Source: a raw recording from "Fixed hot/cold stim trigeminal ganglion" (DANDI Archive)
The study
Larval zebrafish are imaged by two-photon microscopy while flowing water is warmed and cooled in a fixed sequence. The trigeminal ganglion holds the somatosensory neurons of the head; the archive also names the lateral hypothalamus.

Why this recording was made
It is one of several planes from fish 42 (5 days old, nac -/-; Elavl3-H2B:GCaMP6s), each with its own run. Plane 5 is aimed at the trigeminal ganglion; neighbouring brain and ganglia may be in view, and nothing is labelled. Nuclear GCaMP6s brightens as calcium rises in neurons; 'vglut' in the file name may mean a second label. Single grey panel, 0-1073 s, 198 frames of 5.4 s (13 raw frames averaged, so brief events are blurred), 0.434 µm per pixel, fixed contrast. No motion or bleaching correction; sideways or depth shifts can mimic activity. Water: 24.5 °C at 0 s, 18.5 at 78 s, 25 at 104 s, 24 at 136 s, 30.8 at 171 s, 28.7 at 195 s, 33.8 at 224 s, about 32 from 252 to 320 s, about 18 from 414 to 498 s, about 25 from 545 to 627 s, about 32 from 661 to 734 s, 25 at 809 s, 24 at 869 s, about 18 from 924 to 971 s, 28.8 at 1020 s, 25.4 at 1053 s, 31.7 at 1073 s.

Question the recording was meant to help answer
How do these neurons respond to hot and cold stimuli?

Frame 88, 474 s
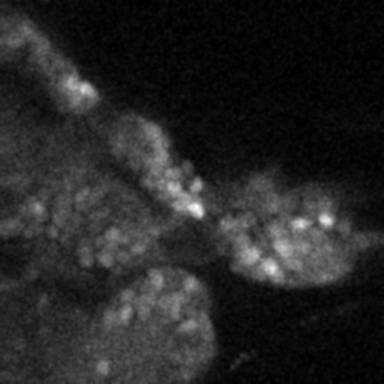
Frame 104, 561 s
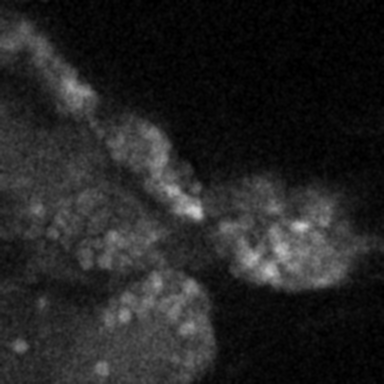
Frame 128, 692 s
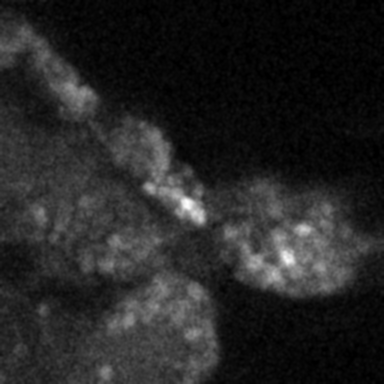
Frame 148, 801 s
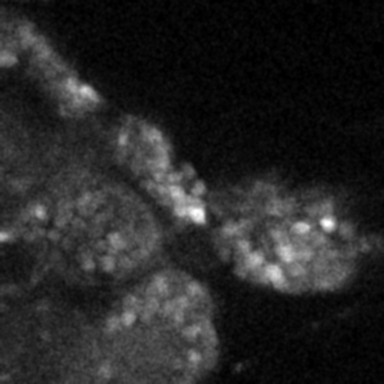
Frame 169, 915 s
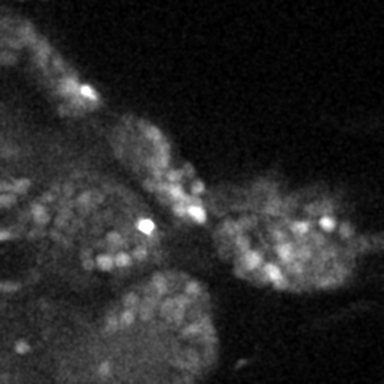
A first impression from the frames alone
A cold-driven sensory neuron depends on thermal history, not water temperature alone. Seen: this nucleus is almost lost near 24 °C after rewarming from 18 °C (534 s) but bright near 26 °C after cooling from 32 °C (801 s). It then fades mostly between 817 and 855 s, while the water drifts only from 25 to 24 °C, and recovers by 893 s when cooling resumes. Its neighbour stays bright throughout. Established: mammalian cool-driven fibres can adapt to background temperature. Inference: the neuron has a moving set point. It also holds its signal through the 18 °C hold, so adaptation may be fast near 25 °C and weak near 18 °C, which a simple rate-of-change detector would not show.

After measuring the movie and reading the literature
Fish cold-sensing neuron adapts to recent temperature
One sensory neuron in the head of a baby zebrafish appears to light up when the water is cooler than it has been over roughly the last minute, rather than at one particular cold temperature.

A cold-sensing nerve cell could report how cold it is, or how much colder it has become. In this recording one neuron in the oval head ganglion of a larval zebrafish can be asked which, because the water passes the same temperatures from different directions.

Three limits come first. There is no volumetric imaging and no static nuclear label; the tissue's own focus changes depend on temperature history and correlate with the cell (-0.73); and within this movie only 1 of 7 cool-driven cells shows the whole pattern.

The central observation is nevertheless there. The nucleus is at its resting level near 24 °C as water rewarms from 18 °C, yet about four times brighter at 26 °C as water cools from 32 °C. While water lingers between 25 and 24 °C its signal decays with a time constant of 40 s, then returns when cooling resumes. One part of the description is wrong: it does not hold its signal at 18 °C. The display is saturated early in the hold and the signal then falls.

A cell comparing present water with a running average over about 50 s would behave this way. That model predicts the untrained half of the recording with R2 0.87-0.89, against 0.39-0.44 for temperature alone and 0.41-0.60 for a leaky cooling rate. It still scores 0.79-0.90 when tissue-shape components are fitted alongside, and only 2 of 24 unselected nuclei in the ganglion follow it well, so it is not a shift of the whole field. The fade is the firmest part, since the main ganglion shape component is the same before and after it; the comparison at 534 s is less secure, because that component differs.

In the five other movies, 48 of 60 cool-driven blobs are dark on rewarming, but only 9 of 60 also fade and recover, in three movies; fish 83 shows it by eye. Among 101 well-fitted blobs of 236, the set point is the best model in 89. Focus was not controlled in those movies.

Faster adaptation in warm than in cold water is not established: two time constants improve the fit only from 0.924 to 0.942, though the warm fade is quicker than predicted. A rate detector with memory of both warming and cooling is the same thing as a moving set point. The cause, channel or circuit, is untested.

The record contains no results. The nearest paper opened describes mouse corneal cold endings that adapt and fall silent on rewarming, and mouse withdrawal follows the difference from the adapted temperature. What remains new is a likely zebrafish example: a new case of a known kind.

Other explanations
Focus / movement (about 15% as main cause). For: tissue components track temperature history; ganglion PC0 differs between the cooling block (-0.62) and the 534 s block (0.07), so that comparison is confounded; lower-lobe PC1 is 0.77, 0.13, 0.25 and vertical shift -2.47, -0.13, -1.52 px in bright, fade and recovery. Against: ganglion PC0 is the same in bright and faded periods (-0.62, -0.64); ganglion images r 0.957 bright-fade; model survives shape components out of sample; shape components alone cross-validate at -0.63 and 0.38 (ganglion), -0.36 and 0.50 (outside).
Absolute cold threshold with slow sensor: rejected for this cell; sensor decay would make rewarming brighter, and decay on rewarming is 6-14 s.
Water lag at the fish: wrong sign.
Bleaching: against, the signal recovers.
Rectified cooling rate with leak: worse, 0.68; best in 5 of 101 blobs.
Bell-shaped static tuning near 25 °C: contradicted by darkness in the 25 °C hold.
Regime-specific adaptation: not needed, not excluded.

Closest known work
Nearest opened: PMC4591370. Mouse corneal cold nerve endings fire on cooling, adapt to a steady temperature and fall silent on rewarming; modelled by calcium-dependent TRPM8 desensitisation with explicit hysteresis. Same: dynamic cooling response, adaptation, silence on rewarming. Differs: mammal, spikes at nerve endings, fast pulses. Left as new: a calcium example in a larval zebrafish head ganglion, with a memory of about 50 s.
PMC7153793 (opened): review; mouse paw withdrawal depends on the difference from the adapted surface temperature, citing Brenner 2014, 'A dynamic set point for thermal adaptation'. Same idea, behavioural.
PMC7468449 (opened): cold-channel review, cites Brenner and threshold modulation by potassium channels.
PMC12633415 (opened): zebrafish trigeminal trpa1b imaging with heat and chemicals; no cooling adaptation in the passages found.
PMC4851551 (opened): fly cool cells; no match for the adaptation words.
PMC4197096 (Brenner 2014) and PMC6618937 (Fujita 2013): not in the open collection.

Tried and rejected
Static tuning with sensor decay; leaky rectified cooling rate; static plus rate; set point plus static drive (0.920, no gain). Two adaptation times (small gain, not cross-validated). Shape components as sole cause. The set-point-plus-nuisance scores of a check (0.19 to 0.93) used a predictor fitted to all data and six components; one fell to 0.19. Replaced by the clean version with 1-4 components in a check (0.79-0.90). With the coarser grid of a check the target scores 0.87 and 0.87.
Adverse: surround annulus also follows the set point (R2 0.73), by only about 0.05 units, so spill-over or focus is possible. In fish 97 the fading blobs are also active near 32 °C and do not recover; 0 of 2 well-fitted blobs there favour the set point by over 0.1. In fish 42 plane 2 none of 24 shows fade plus recovery, although the set point fits 32 of 32 well-fitted blobs.
Noted, not separated from start-of-run movement: the first 24-to-18 °C step gives 0.50, the last 0.64.
Averaging and excerpting: 5.4 s averaging cannot create 40 s decays; the fixed white level did create the apparent early plateau at 18 °C; gamma was undone before measuring.

